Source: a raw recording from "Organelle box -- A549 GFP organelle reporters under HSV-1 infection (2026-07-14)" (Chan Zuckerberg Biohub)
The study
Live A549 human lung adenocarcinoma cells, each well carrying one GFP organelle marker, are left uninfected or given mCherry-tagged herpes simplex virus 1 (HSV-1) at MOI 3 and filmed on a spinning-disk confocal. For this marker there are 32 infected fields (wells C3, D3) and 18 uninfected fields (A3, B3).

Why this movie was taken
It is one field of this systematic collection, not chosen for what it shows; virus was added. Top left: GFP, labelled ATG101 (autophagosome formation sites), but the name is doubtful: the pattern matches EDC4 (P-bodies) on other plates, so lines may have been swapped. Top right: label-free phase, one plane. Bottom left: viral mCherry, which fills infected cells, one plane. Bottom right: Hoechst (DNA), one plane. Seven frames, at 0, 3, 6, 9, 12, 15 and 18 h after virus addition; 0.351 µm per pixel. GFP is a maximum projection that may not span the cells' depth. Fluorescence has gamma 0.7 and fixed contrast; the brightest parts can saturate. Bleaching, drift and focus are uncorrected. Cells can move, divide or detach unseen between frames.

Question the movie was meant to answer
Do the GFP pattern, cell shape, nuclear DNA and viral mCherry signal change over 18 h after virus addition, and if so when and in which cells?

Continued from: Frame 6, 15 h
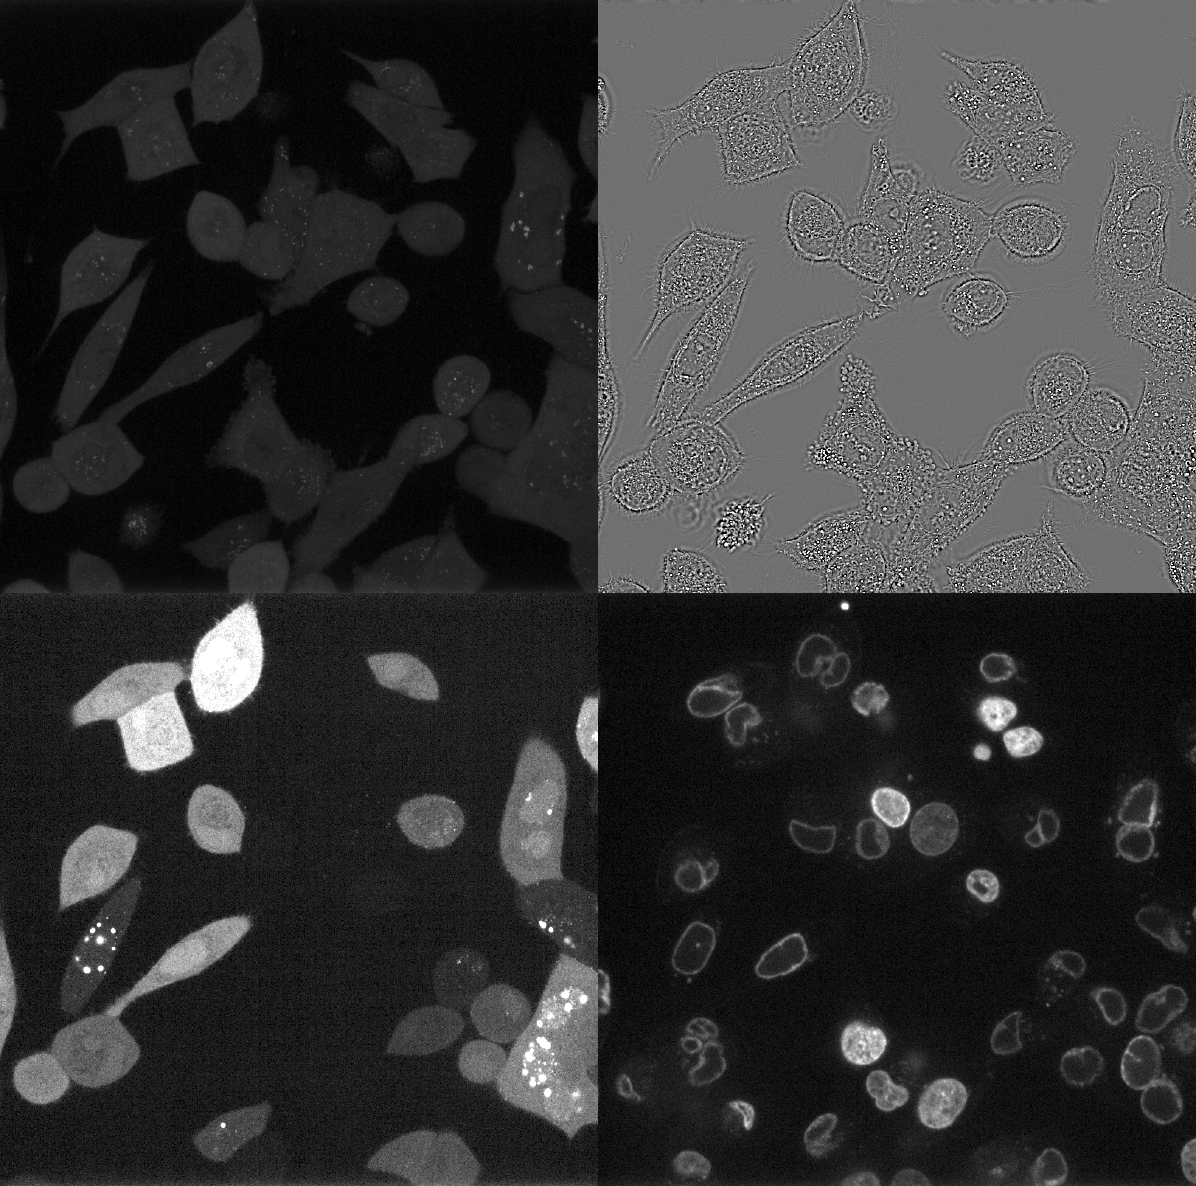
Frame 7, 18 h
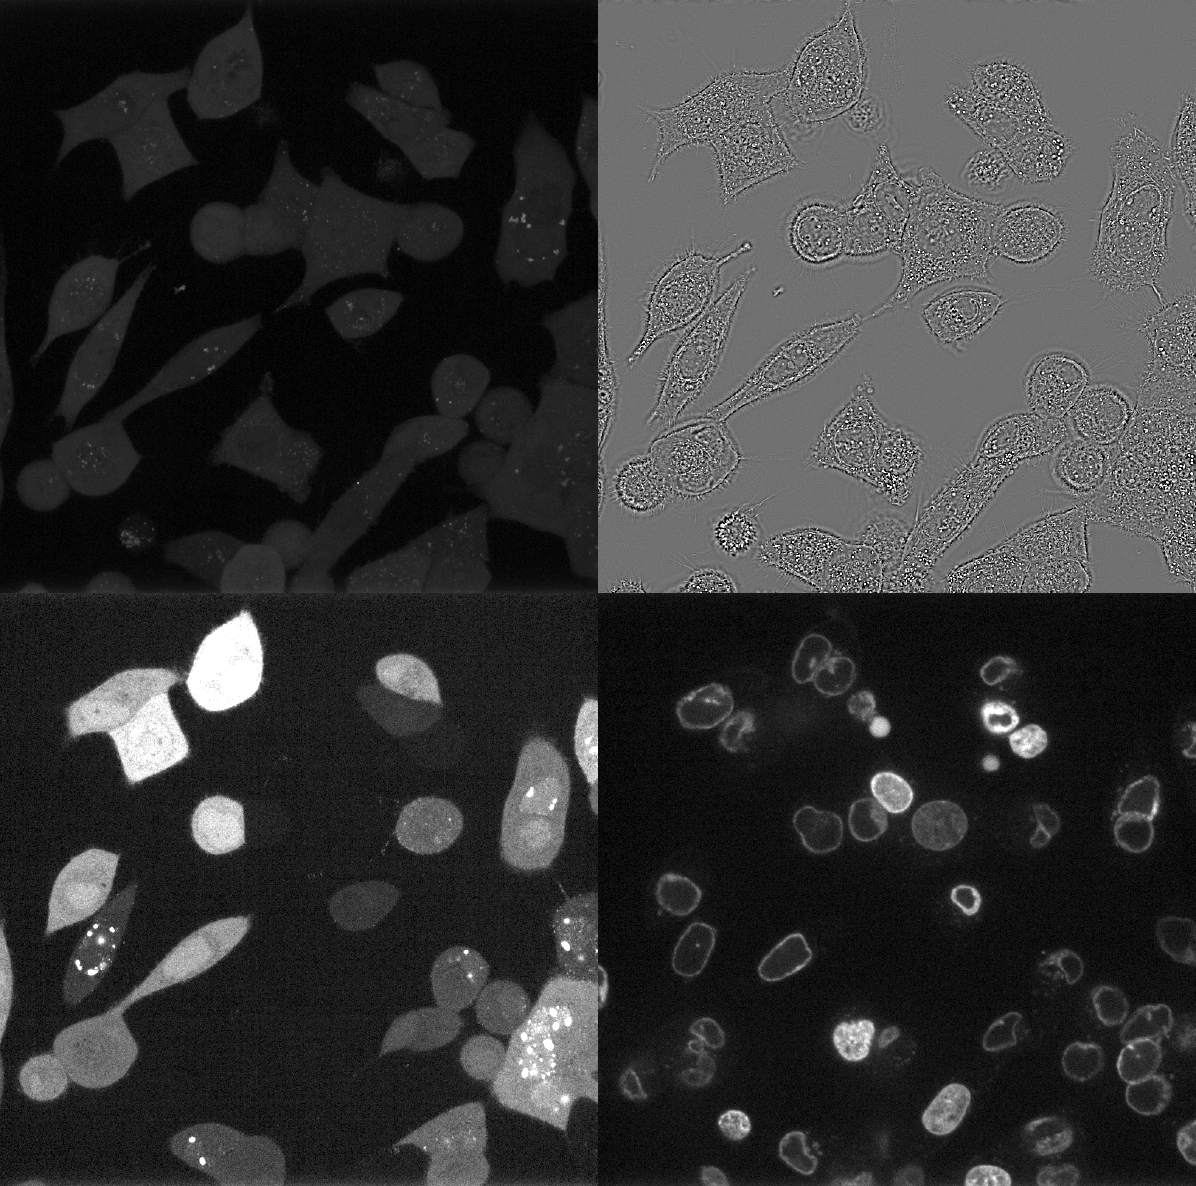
The late-infecting cells are now crossing into visible infection, and chromatin displacement again accompanies reporter onset. The small oval cell below the central group, barely mCherry-positive at 15 h, has become pointed, gained clear mCherry, and extended its nuclear cavity until only a thick DNA rim remains. In the upper separate group a filled, textured nucleus has opened a cleared center within these 3 h as its cell became faintly positive, while its neighbor keeps textured DNA and almost no mCherry. The half-cleared rounded cell beside the oval one remains dim. Growing replication compartments probably pushed the chromatin outward.

In established infections, diffuse mCherry keeps rising in several cells, and the brightest are saturated. One rounded cell of the lower cluster gains brighter foci. In the spindle some foci have merged, but most still sit just inside the nuclear rim with one bright focus near the center, much as at 12 h, so no outward gathering is seen.

GFP puncta persist in the tall spread cell and are prominent in the newly positive oval cell. The diffuse GFP pool is now about 45% dimmer than at 0 h, and cells cover about a third of the field instead of nearly two thirds. Uninfected cells keep their GFP level and fill their fields, so both losses fit infection, probably with host shutoff contributing to the dimming. Several central and lower cells with filled nuclei remain mCherry-negative. The granular dead body's DNA now looks round and mottled rather than crescent-shaped, so the crescent may have been partly a focal-plane effect.

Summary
HSV-1 uses the host nucleus to express and copy its DNA, and these A549 cells pass through that program asynchronously. At 0 h they were spread, with a diffuse GFP-tagged protein pool, variable puncta and mostly textured nuclei. By 6 h many had rounded or narrowed to spindles, and some chromatin was moving toward the nuclear rim. At 9 h about a dozen cells clearly showed mCherry, and many nuclei had become DNA rims around cleared interiors, probably occupied by growing viral replication compartments. From 12 to 15 h viral protein accumulated strongly, filling most positive cells but forming intense nuclear foci in a few. Some rounded cells spread again, so rounding was partly reversible. From 15 to 18 h late cells cleared their chromatin as they became positive, while several with filled nuclei remained negative. Granular dead bodies never showed mCherry, but they were present by 9 h and may predate viral killing. GFP puncta dispersed, persisted or merged in different cells, and some infected cells briefly formed GFP fibres or networks, as the diffuse pool dimmed by nearly half.

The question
The movie answers much of this. Viral expression is clear: no mCherry at 0–6 h, first signal at 9 h, strong increase by 15 h and late onset in some cells at 15–18 h. Chromatin margination is clear from 9 h, sometimes before detectable mCherry; in late cells the two appear together. Cell shape changes by 6 h: covered area falls from 62% at 0 h to 34% at 18 h, whereas two uninfected fields (wells A3 and B3) spread and fill, so the retraction goes with virus exposure, even though some mCherry-negative cells also retract. GFP changes in three ways. Puncta drop at 3 h equally without virus, so that step is not viral. The diffuse pool falls about 45% by 18 h but stays level or rises in uninfected cells, which argues against bleaching and fits host shutoff, cell rounding or both. Fibres or networks appear at 9–12 h in some infected cells, and the tall positive cell's puncta become fewer and larger (9–15 h). The doubtful marker name prevents a specific molecular conclusion.

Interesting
1. Two adjacent cells, each with one nucleus at 6 h, appear at 9 h as the tall binucleate cell, with one outline in phase and GFP that mCherry fills evenly. The large focus-bearing cell also seems to contain several hollow nuclei. Infection might drive fusion; confidence is moderate, since overlap is possible and other binucleate cells existed at 0 h. Test with membrane dye, mixed-colour cells and faster 3D imaging.

2. The GFP-tagged protein briefly formed perinuclear fibres or branching networks in infected cells, clearest at 12 h in the spindle and largely gone there by 15 h. Two other infected fields show them and two uninfected fields do not, so the link to infection is fairly sure, but the structure is unknown. Test by confirming the line's identity and co-staining for ER, mitochondria and microtubules.

3. Cells with bright, textured nuclei at 0 h tended to be slow to infect: two cleared only at 15–18 h and several never did. A bright nucleus in the tall cell cleared by 15 h, after the probable fusion. The trend recurs in another field of this well but not in one from well D3, so it is tentative. Cell-cycle state, reported elsewhere to affect HSV-1 infection in some conditions but not others [PMC5671993], or greater Hoechst uptake might contribute. Test with FUCCI and Hoechst-free wells.

4. The spindle built intense mCherry foci with little diffuse signal, while most cells filled diffusely. This could mark capsid assembly, aggregation of a tagged viral protein or stalled expression; the difference is clear, its meaning is not. Test with capsid and ICP8 staining and correlative electron microscopy.

